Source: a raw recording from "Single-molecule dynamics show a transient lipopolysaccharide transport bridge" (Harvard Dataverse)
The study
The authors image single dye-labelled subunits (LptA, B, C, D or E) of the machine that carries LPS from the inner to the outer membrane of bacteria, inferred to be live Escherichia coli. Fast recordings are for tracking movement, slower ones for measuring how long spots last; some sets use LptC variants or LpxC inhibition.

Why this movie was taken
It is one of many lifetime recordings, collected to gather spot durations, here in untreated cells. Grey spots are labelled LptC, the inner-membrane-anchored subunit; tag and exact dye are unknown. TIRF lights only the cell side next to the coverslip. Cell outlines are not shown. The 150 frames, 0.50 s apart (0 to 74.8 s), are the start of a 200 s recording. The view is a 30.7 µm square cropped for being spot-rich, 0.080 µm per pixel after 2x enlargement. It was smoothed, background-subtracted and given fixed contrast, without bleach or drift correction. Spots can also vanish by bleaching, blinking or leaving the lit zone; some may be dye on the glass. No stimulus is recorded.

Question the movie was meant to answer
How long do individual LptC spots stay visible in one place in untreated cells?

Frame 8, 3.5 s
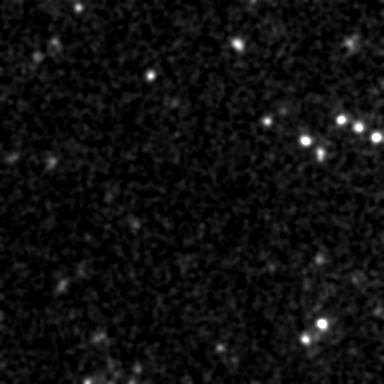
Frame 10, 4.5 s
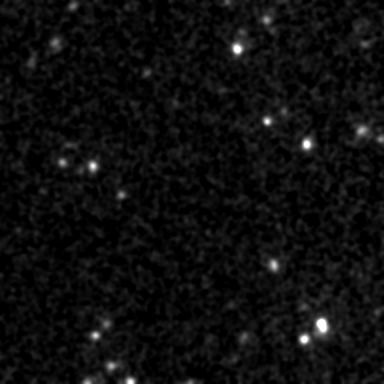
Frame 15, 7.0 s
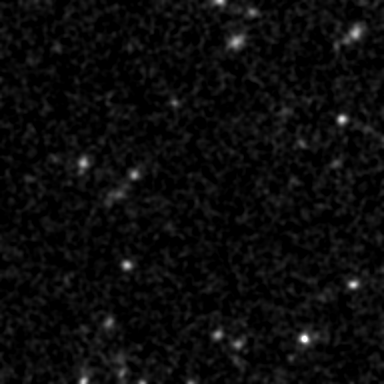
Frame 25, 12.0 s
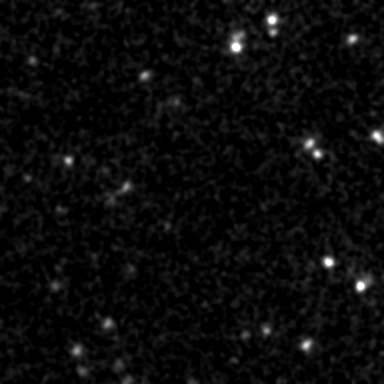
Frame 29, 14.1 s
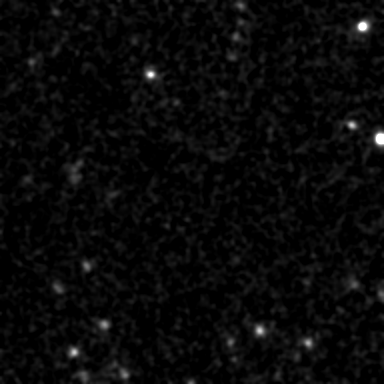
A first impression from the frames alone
One place in a nearly dark cell is lit again and again for over a minute. Frames: a compact spot at 3.5 s, the 14.1–18.1 s hold, weaker spots at 12.0, 23.1 and 25.6 s, and a spot at 72.3 s all lie within roughly 0.5 µm. The notes linked only the first of these to the long hold. A second stop about 1 µm away is lit near 29 s and again near 59.7 s. Inference: a long-lived acceptor such as LptD/E may mark a place where successive LptC molecules stop. In a cell with so few molecules, crowding explains this less easily. Alternatives are a small cell–glass contact that is the only well-lit patch, or a dye with long dark periods.

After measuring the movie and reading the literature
Repeat flashes need no special docking place
In one faint bacterium, flashes of labelled LptC near one end are real but mostly not at the same point, and they return there no more often than a molecule wandering in the membrane would by chance.

Two limits first. The deciding test, LptD in a second colour, cannot be run here; and the case is one cell.

LptC sits in the inner membrane and must meet partners fixed in the rigid outer membrane. If one such partner caught successive LptC molecules, flashes should recur at one point more often than wandering brings them.

The flashes are real and drift is small. They are mostly not one point. The long stop at 14.1-18.1 s is steady to a few hundredths of a micrometre; of the five other flashes named near it (3.5, 12.0, 23.1, 25.6, 72.3 s) only the first is close, at 0.11 um, and four lie 0.32-0.49 um off. The 'second stop' is two positions 0.31 um apart, although frames beside them come closer.

The stills hid what happens between. Spots appear one at a time (59 of 62 frames): at one end until 18 s, mid-cell at 28-30 s, the other end at 40-44 s, mid-cell at 59-61 s, and the first end at 70-72 s. This could be one molecule making a round trip. Positions across dark gaps do match better than reordered segments (0.43 against 1.67 um). But the same test passes simulated tracks with one or two replacements 97-98% of the time, and the 7-8 s gaps hardly discriminate. Five or more replacements are unlikely. One molecule is thus likely, not shown.

The main question does not hinge on that. Bounded diffusion through the stop predicts at least as many near returns as seen, in a flat model and on a curved cell with an unlit side (4.0% expected, 3.9% seen within 0.15 um). In five movies stops do not recur at cleared sites more than local density predicts. Against this, one crowded LptC movie has an excess when sites need not go dark (47 against 24.7), which missed frames of one stop could produce.

The excerpt and processing cannot create the flashes, but showing selected stills made separate positions look like one place. Slight clipping at the long stop does not move it. A lit contact patch is contradicted by spots along about 4 um of cell.

Seen: a 4.5 s stop, then movement again. Free diffusion does not give it. Its cause is untested. About 11% of detected holds in this movie last as long. Nearest opened paper: PMC11898776, which argues outer-membrane docking points are not limiting. The source paper was unreadable.

Verdict: real flashes, loosely co-located; a revisited acceptor is not supported, and nothing new is left.

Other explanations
1. Long-lived LptD/E acceptor visited by successive molecules: about 4%. Against: 4 of 5 visits are 0.32-0.49 um off; revisits not above diffusion in two simulations; no recurrence at cleared sites. For: 3.5 s at 0.11 um and 71.8 s at 0.08 um (blurred).
2. One molecule re-binding one acceptor: about 4%. Rests on the same two one-frame returns.
3. Several molecules in turn with no special site: about 30% for 1-2 replacements, low for 5 or more. This is compatible with the main claim.
4. Small contact patch as the only lit region: about 2%. Spots occur along about 4 um of cell, including its far end at 36-48 s.
5. Dye on glass or a dye with long dark periods at a fixed point: about 2%. Positions move away and return.
6. Noise, drift, display: excluded as cause of the flashes. Slight clipping at the hold exists.
The second-colour LptD test that would decide 1 and 2, and the remaining 125 s, were not available.

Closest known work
Nearest opened: PMC11898776. New LPS enters the E. coli cylinder and division site but not the poles, while LptD-Halo stays at the poles; it argues OM docking points are not limiting. Same machine; it does not follow single LptC or revisits.
PMC11912417 (opened): LPS and OmpF are immobile in the OM, LptD forms randomly distributed islands. Makes fixed acceptors possible; no LptC stops.
PMC5147803 (opened): single-molecule tracking of IM TonB and OM FepA, both confined (radius about 0.27 and 0.18 um). Same kind of measurement; positions here span about 4 um over tens of seconds.
PMC10842706 (source, not openable): by title, transient bridges; stop-and-go of LptC would fit.
Left as new: nothing supported.

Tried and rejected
My first reading, that continuity across gaps proves one molecule, was tested with simulated replacements and narrowed: 1-2 replacements cannot be excluded.
Recurrence without the clearing rule: excess in other2, not significant with it (14 vs 10.6, P=0.17). The rule also lowers counts (2-14 pairs), so that null is weaker. The positive control (20% planted, power 0.95-1.0) was run without the rule; the stricter test has no control of its own. LptA holds recur less than the null, so the null may be imperfect.
The D estimate comes from the same track. Masks merge touching cells. At 4.5 MAD noise peaks abound (14,665 detections), hence SNR>8. One mistyped id.

